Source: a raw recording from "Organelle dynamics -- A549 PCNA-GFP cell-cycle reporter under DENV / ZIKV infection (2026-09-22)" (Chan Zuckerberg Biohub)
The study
A549 human lung adenocarcinoma cells, endogenously tagged with PCNA-GFP, were left uninfected or infected with dengue or Zika virus at MOI 5 (70,000 cells seeded per well) and filmed live on a microscope combining label-free and light-sheet imaging. The collection allows cell-cycle state and cell appearance to be compared between conditions; 28 fields were filmed per condition.

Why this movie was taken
It is one field of the Zika well (C4), not selected for what it shows, so it may be uneventful. Left panel: fluorescence, white = PCNA, a cell-cycle reporter that marks DNA replication foci in S phase. Right panel: label-free phase of the same field, one plane. 91 frames, 30 min apart, from 3 h to 48 h after infection; 0.227 µm per pixel. No channel reports which cells are infected. The fluorescence is a projection that may not span the cells' whole depth, shown with gamma 0.55 and fixed contrast; the brightest parts can saturate. Bleaching, drift and focus are uncorrected. Fields of one well can overlap, so they are not independent replicates.

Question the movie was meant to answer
How do PCNA signal, cell-cycle progression and cell morphology behave over time in a culture exposed to Zika virus, compared with uninfected and dengue-infected wells?

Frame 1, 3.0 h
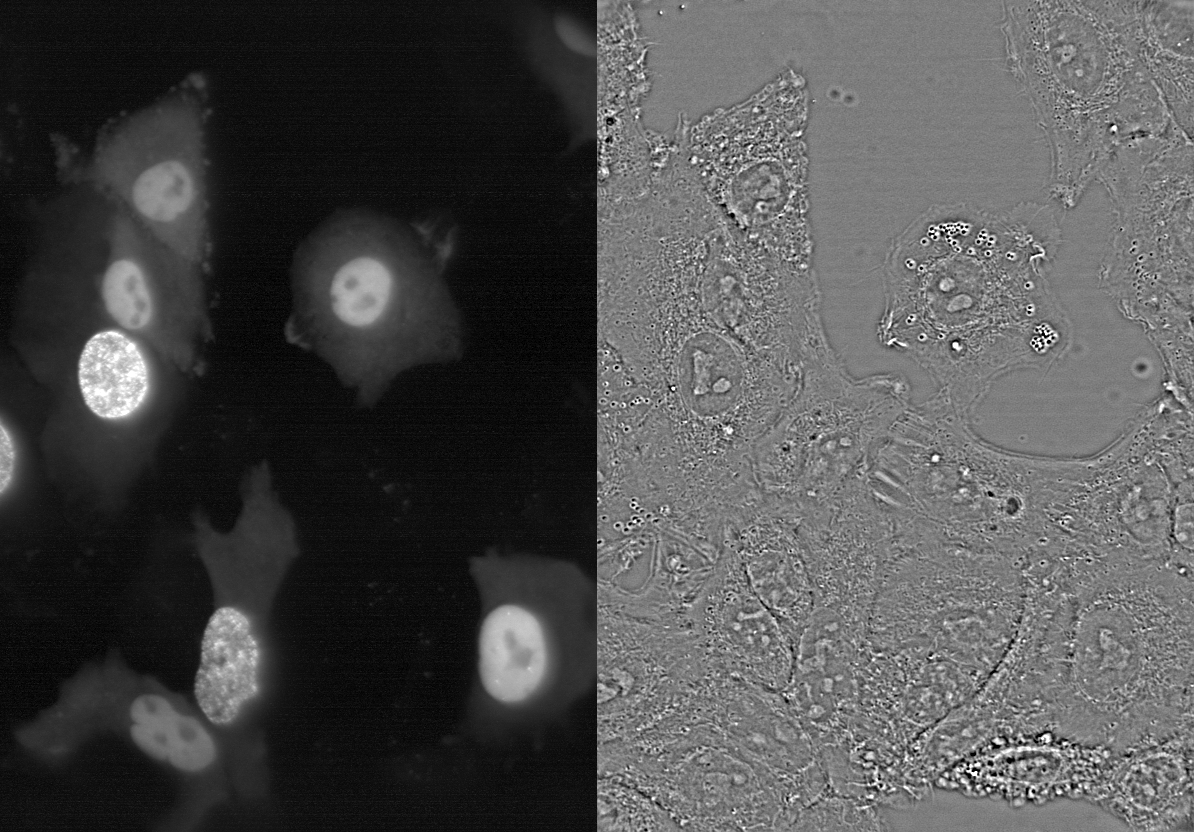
A549 cells, an epithelial-like lung cancer line, are cycling here as a loosely confluent sheet with a cell-free gap. PCNA is the sliding clamp that tethers DNA polymerases to the template: it is spread through the nucleus in G1 and G2 and gathers at replication sites in S phase, so its pattern reports cell-cycle stage. Zika virus is known to copy its RNA on remodelled ER membranes in the cytoplasm, so any effect on the host cycle would come through viral proteins, stress or innate signalling. The movie asks whether such effects emerge over 45 h.

At 3 h, the culture is asynchronous. Three nuclei, one cut by the field edge, carry dense PCNA foci throughout, so these cells are replicating DNA. The others hold smooth PCNA that spares the nucleoli, fitting G1 or G2; the large, bright one is possibly in G2. Phase shows many more nuclei than PCNA does, so many cells express little or no detectable reporter, and its readout covers a subset.

Most cells are flat and spread, with clear nucleoli. One isolated cell holds clustered round droplets or vacuoles, and one at the lower edge is contracted and granular. So early in infection, neither can be attributed to virus.

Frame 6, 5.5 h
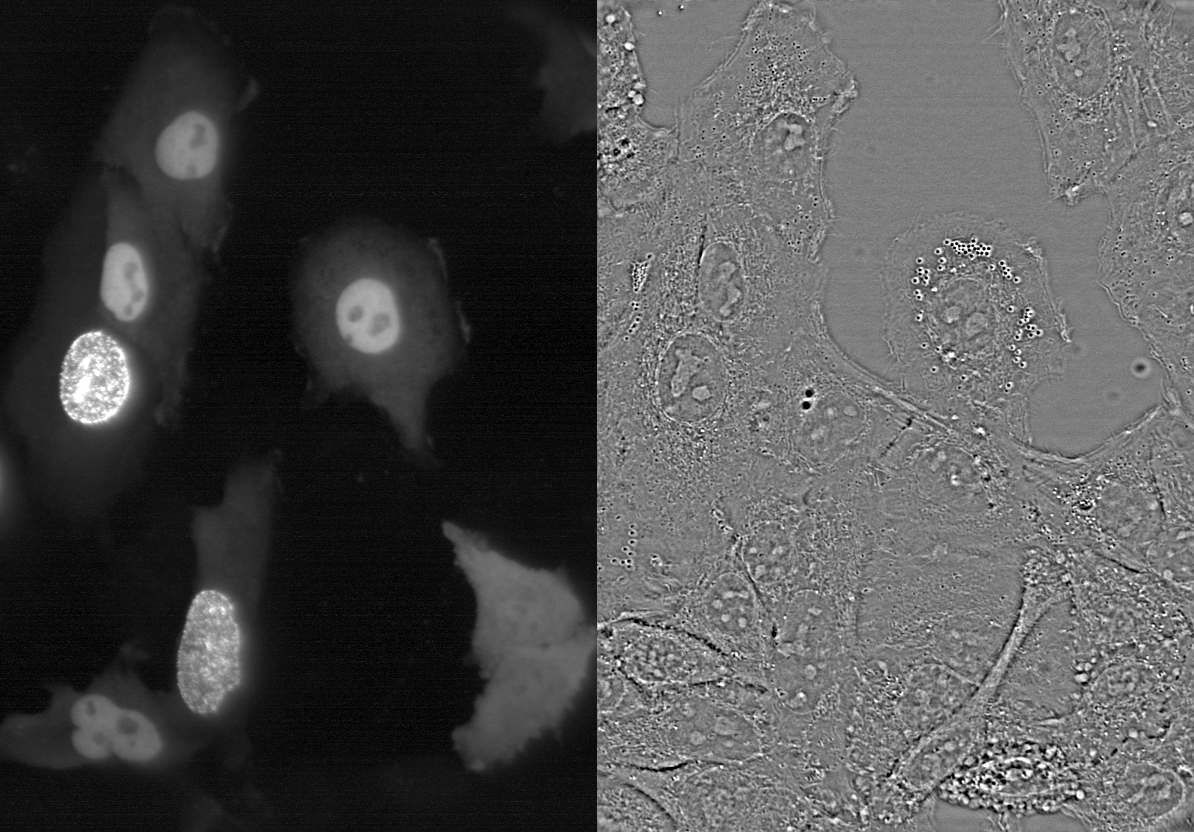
The bright-nucleus cell near the edge completed mitosis, which supports the earlier guess of G2. PCNA was still nuclear at 4.0 h but filled the whole, still angular cell at 4.5 h, as expected once the nuclear envelope breaks down and the clamp disperses. Two rounded daughters were present at 5.0 h and were respreading by 5.5 h. Their PCNA is not yet clearly concentrated in nuclei, so re-import is probably incomplete. At this stage, division and re-adhesion work in this cell, though its infection status is unknown.

The upper S-phase nucleus shifted from evenly scattered foci to brighter clusters around its nucleolus and at its rim. This fits a move from early toward mid S phase, as replication reaches later-replicating heterochromatin. The lower S-phase nucleus keeps mostly fine foci, while the smooth nuclei stay smooth. An unlabelled cell at the left rounded up and then flattened, possibly also dividing. The droplet-laden and contracted cells persist, with no general cytopathic change.

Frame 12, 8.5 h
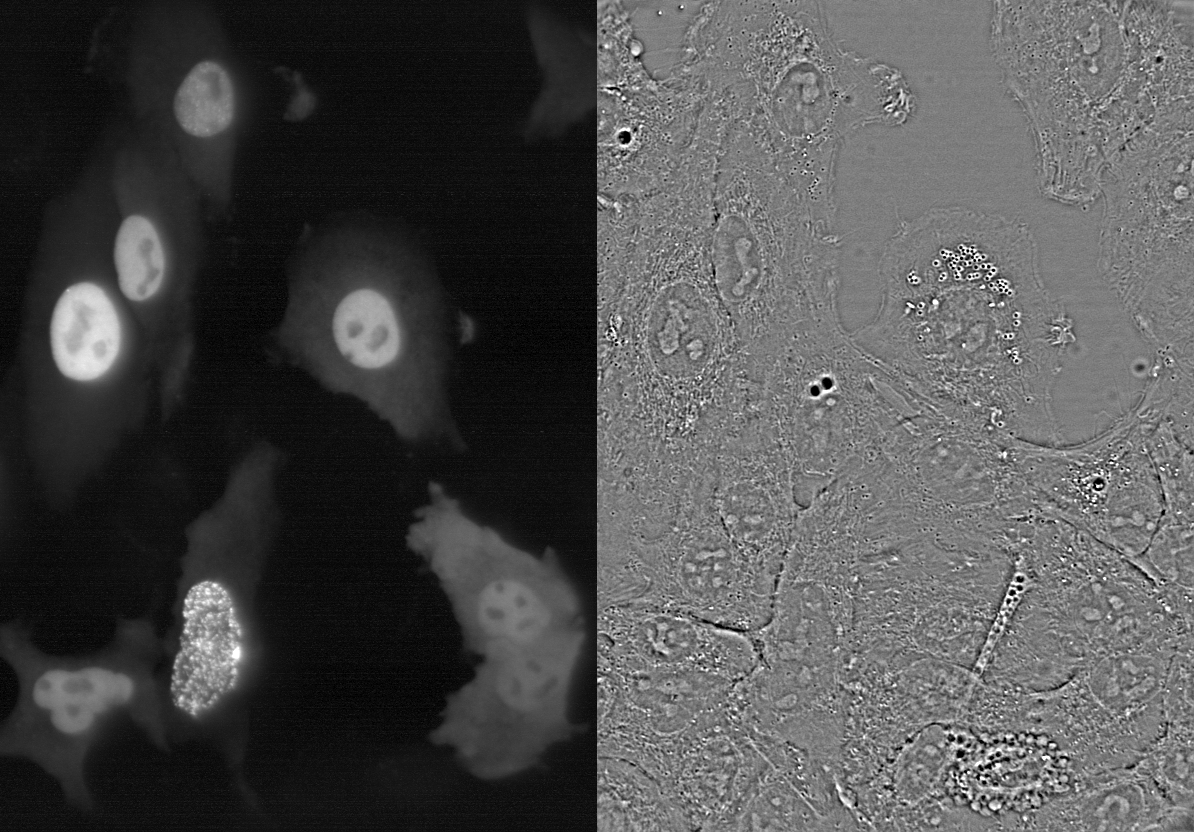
The upper S-phase cell finishes replicating its genome and enters G2. Its PCNA foci merge into fewer, coarser clumps by 7.0 h, the late-S pattern expected as the last heterochromatin is copied. By 7.5 h most clamp is diffuse, with a few residual foci at the nuclear rim and nucleoli, and by 8.5 h the nucleus is smooth and bright. PCNA has probably been unloaded from finished DNA rather than lost. The lower S-phase cell advances more slowly: its foci sharpen and brighten at the rim, suggesting mid S. The top nucleus turns finely mottled by 8.5 h, possibly early S.

The daughters' nuclei now stand out above the cytoplasm with PCNA-free nucleoli, so nuclear import has resumed in early G1, supporting the earlier reading. An unlabelled cell at the lower edge rounded at 6.0 h and then flattened, possibly a mitosis.

The isolated cell's droplets gather on one side of its nucleus, and the contracted cell looks more vacuolated; neither change identifies infection. Cycling continues without a visible block.

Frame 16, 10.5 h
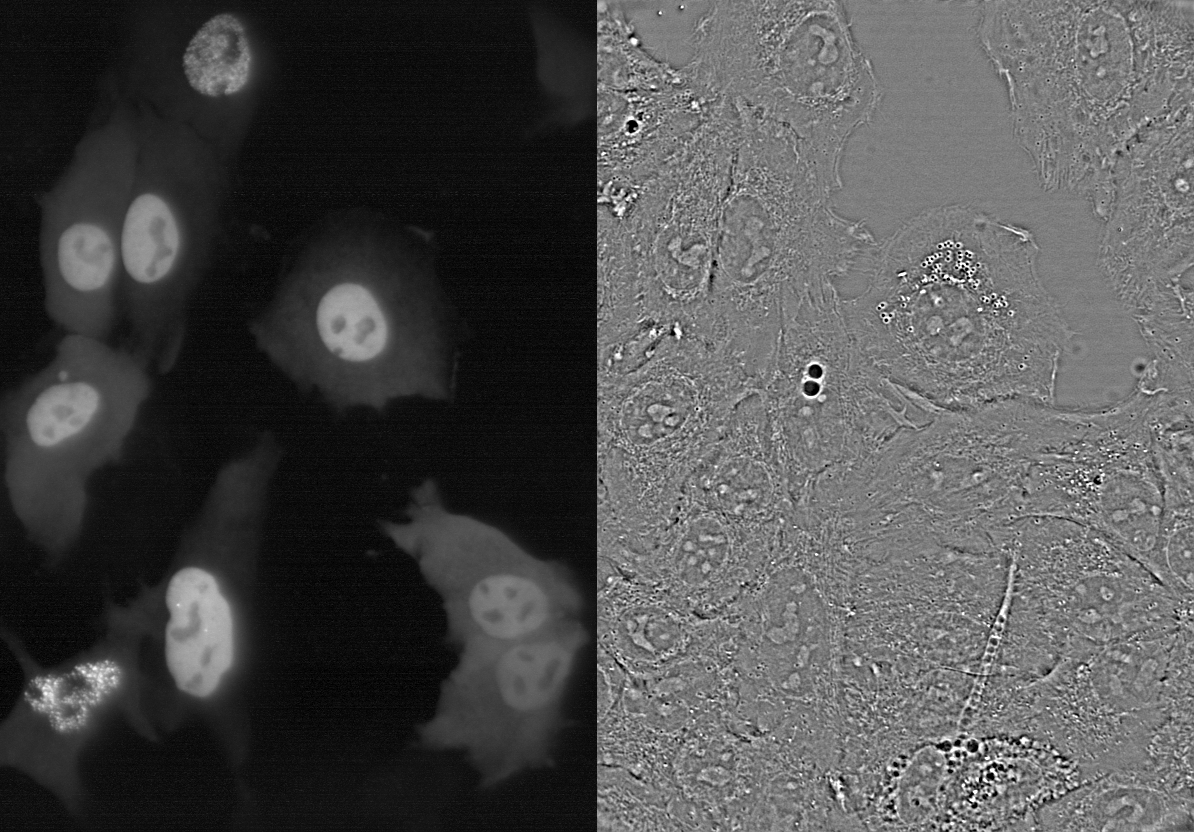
The large nucleus with bright, smooth PCNA, probably the cell I placed in G2 at 8.5 h, divides. By 9.0 h its clamp fills a contracted, still elongated cell, implying nuclear envelope breakdown, and by 9.5 h two daughters are present. Their nuclei already retain some PCNA then and are distinct and respreading by 10.0 h, so re-import is much faster than in the earlier pair, whose nuclei are still only moderately above cytoplasm. A small PCNA-positive body beside one new nucleus may be a micronucleus. If the identity is right, G2 was brief.

The lower S-phase cell completes replication: foci coarsen into fewer large clusters by 10.0 h, and by 10.5 h most clamp is diffuse with a few residual spots, suggesting entry into G2. The top nucleus gains clear foci from 9.0 h, confirming S-phase entry. The lobed lower-left nucleus stays smooth through 10.0 h, then fills with foci by 10.5 h as replication begins.

S-phase entry, S-phase exit and mitosis thus all continue. The contracted cell remains vacuolated, with its cause unknown.

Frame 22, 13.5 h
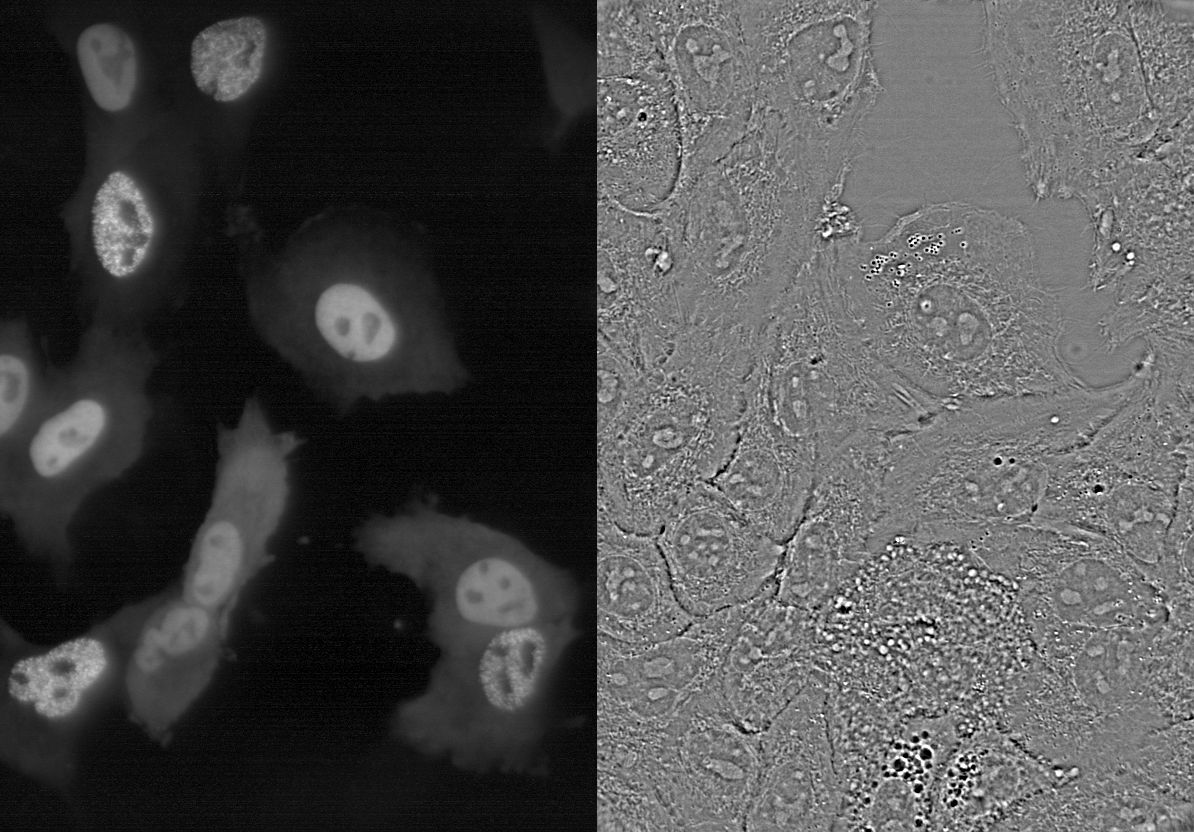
The lower cell that had just finished replicating passes through a short G2 and divides, a second case supporting the brief G2 I inferred earlier. Its last PCNA spots are gone by 11.5 h, and the clamp is still nuclear but the nucleus compact and lumpy at 12.0 h, probably prophase. Two daughters, blebbing and with dispersed PCNA, are present by 12.5 h. They respread as PCNA re-enters their nuclei; one nucleus looks lobed, perhaps from uneven reassembly.

At lower right, one daughter of the 5.0 h division gains replication foci from 12.0 h, a G1 of roughly 7 h, while its sister stays smooth. An upper-left nucleus also enters S phase at about 12.0 h.

Unlabelled cells round up in the lower region and at the right edge, then flatten, probably after mitosis. The new granular patch resembles the respreading PCNA-positive daughters, so it need not be cytopathic. My "contracted cell" may be two adjacent vacuolated cells. Cycling shows no visible block.

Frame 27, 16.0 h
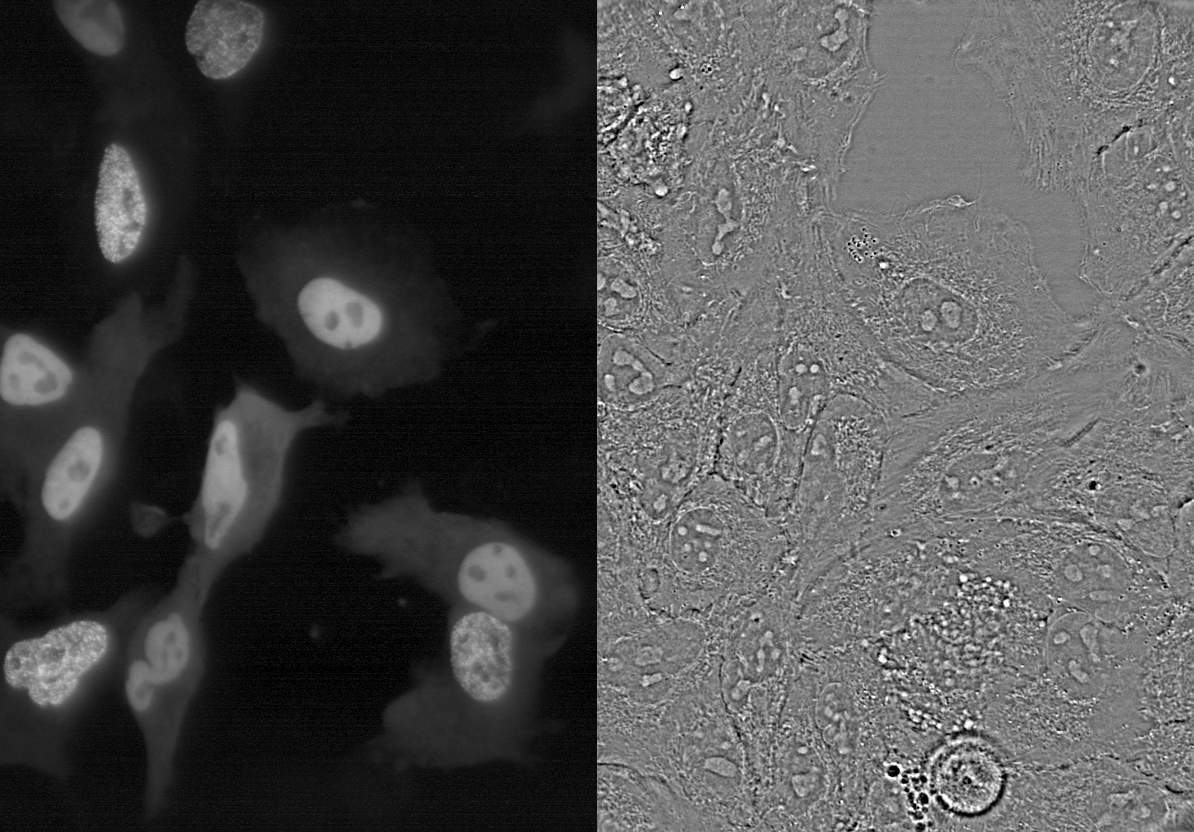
The newest daughters rebuild their interphase nuclei and spread apart, while replication continues in four other cells. PCNA gradually accumulates over cytoplasm in both daughter nuclei. The upper one elongates as its cell stretches, and a thin cytoplasmic link remains between the pair. The lower one is still deeply lobed 3.5 h after division, so the odd shape was not transient, though its cause is unknown.

In the lower-right S-phase nucleus, PCNA becomes finer and more even as the nucleus rounds up. Its sister stays smooth about 11 h after birth, so the two have diverged in G1 length.

At the lower edge, the right-hand vacuolated cell contracts, then is spherical from 15.5 h, probably in mitosis although death remains possible. An upper-left cell rounds up at 15.5 h and becomes granular by 16.0 h, perhaps dividing.

The granular patch shrinks but outlasts the labelled daughters' recovery, weakening my respreading explanation. The isolated cell shows fewer droplets, through consumption or a focus change.

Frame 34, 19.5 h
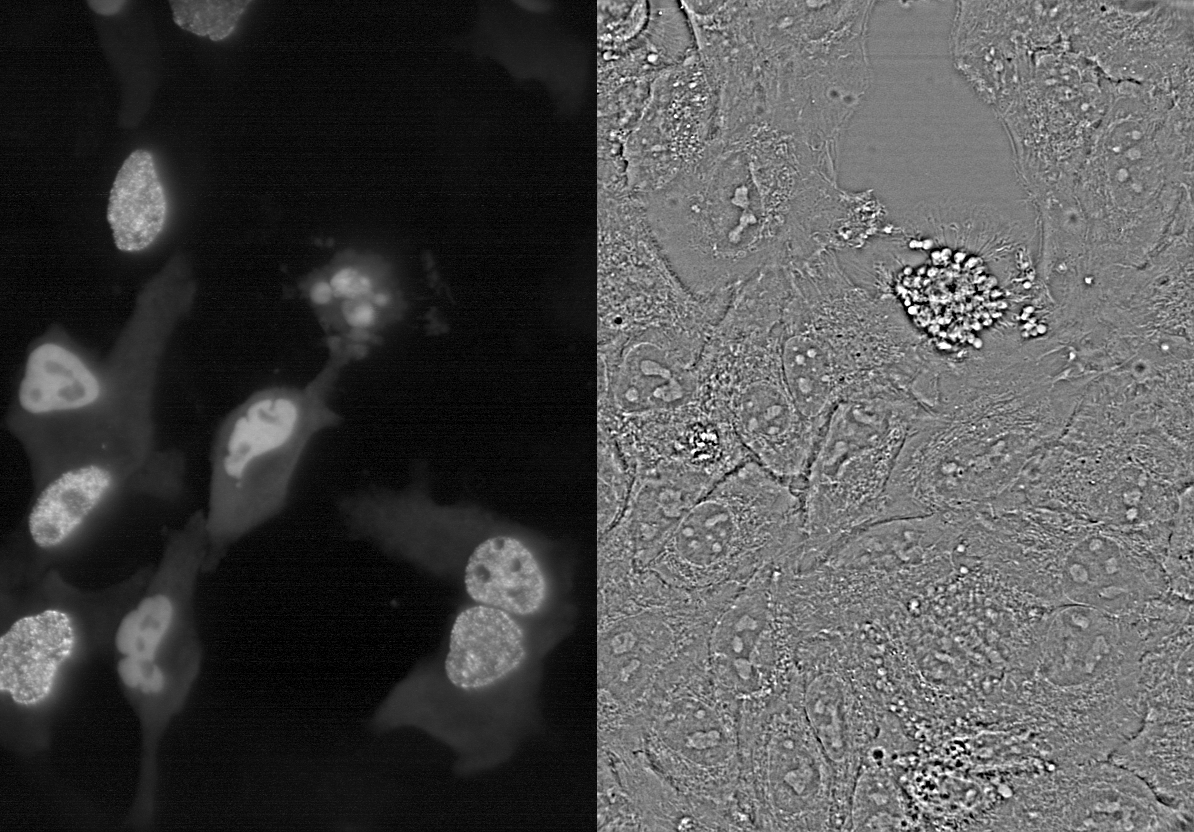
The isolated droplet-bearing cell dies, probably by apoptosis, in the first clear death among the labelled cells. At 19.0 h it is still spread, with a smooth, intact PCNA nucleus. By 19.5 h it has collapsed into a blebbed mass, leaving cell fragments around it, and its PCNA is split into several rounded bodies, suggesting nuclear fragmentation. Lack of foci beforehand argues against death during S phase. Zika can kill A549 cells, but spontaneous death or light damage would look alike.

Neighbours keep cycling. The lagging lower-right sister starts replicating at 17.0 h, about 12 h after birth versus 7 h for its twin, so its G1 was simply longer. At the left, the lower daughter of the 9.5 h division, which had the micronucleus-like body beside it, has foci by 18.0 h after a G1 of about 8.5 h. The spherical lower cell becomes two rounded bodies by 16.5 h and respreads, supporting mitosis.

The younger daughters' cytoplasmic link thins. The lower nucleus remains lobed and the upper becomes indented, so abnormal nuclear shape now affects both.

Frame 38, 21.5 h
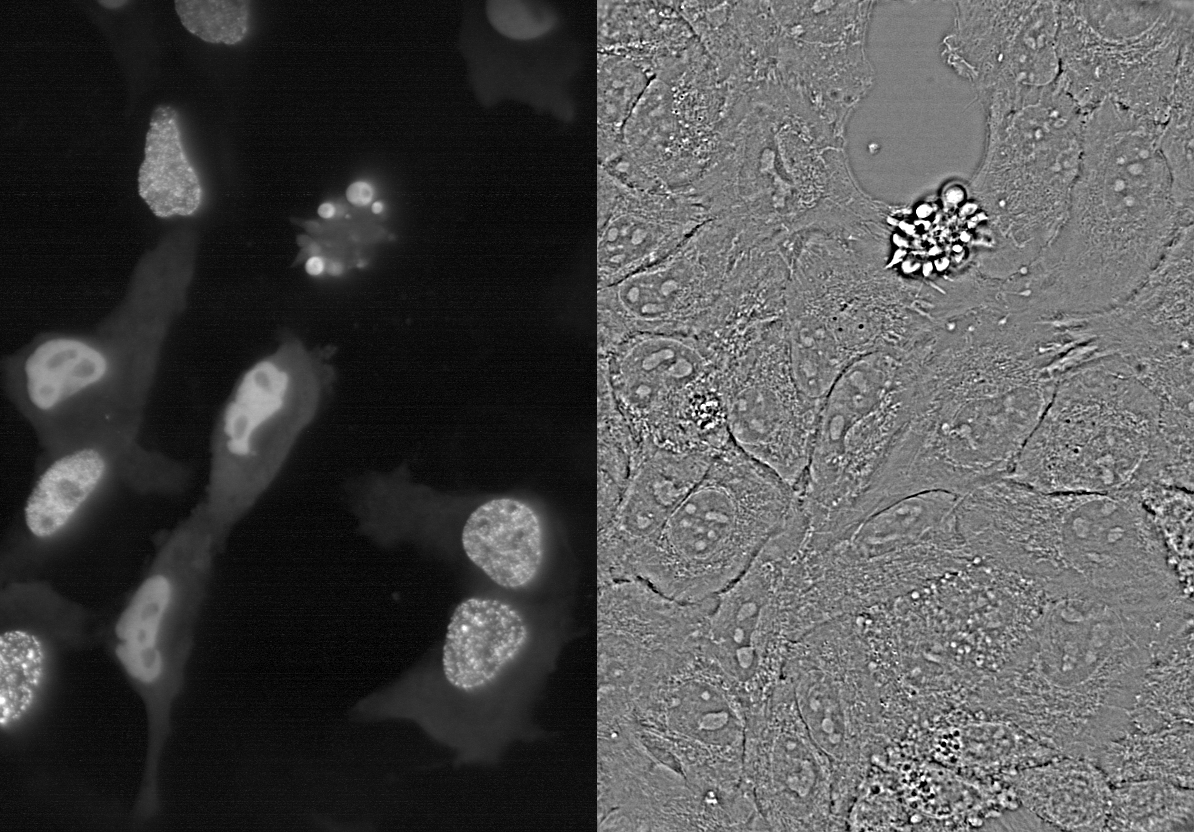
The dying cell completes its breakdown as an apoptotic-looking corpse. Its PCNA-bearing contents separate into discrete spheres, some bright-rimmed, by 20.5 h, and the remains then contract into a compact, detached cluster by 21.5 h. The spheres still hold PCNA-GFP, so they have probably not lysed, which favours apoptosis over necrosis but does not reveal the trigger. Neighbouring cells advance into the vacated space, narrowing the gap. The upper lobed daughter reached toward the corpse until 20.0 h, then withdrew.

Replication continues elsewhere. The lower of the two lower-right sisters gathers PCNA into coarser, brighter clusters, as does the nucleus at the left edge, suggesting progress beyond early S phase. The upper sister stays more finely speckled. Both younger daughters remain smooth about 9 h after division, probably in G1; the lower nucleus is less lobed, so its distortion is partly reversible.

Unlabelled cells appear rounded at the lower right at 21.0 h and flatter by 21.5 h, possibly after mitosis. The vacuolated lower cell persists without collapsing, so death is not yet widespread.

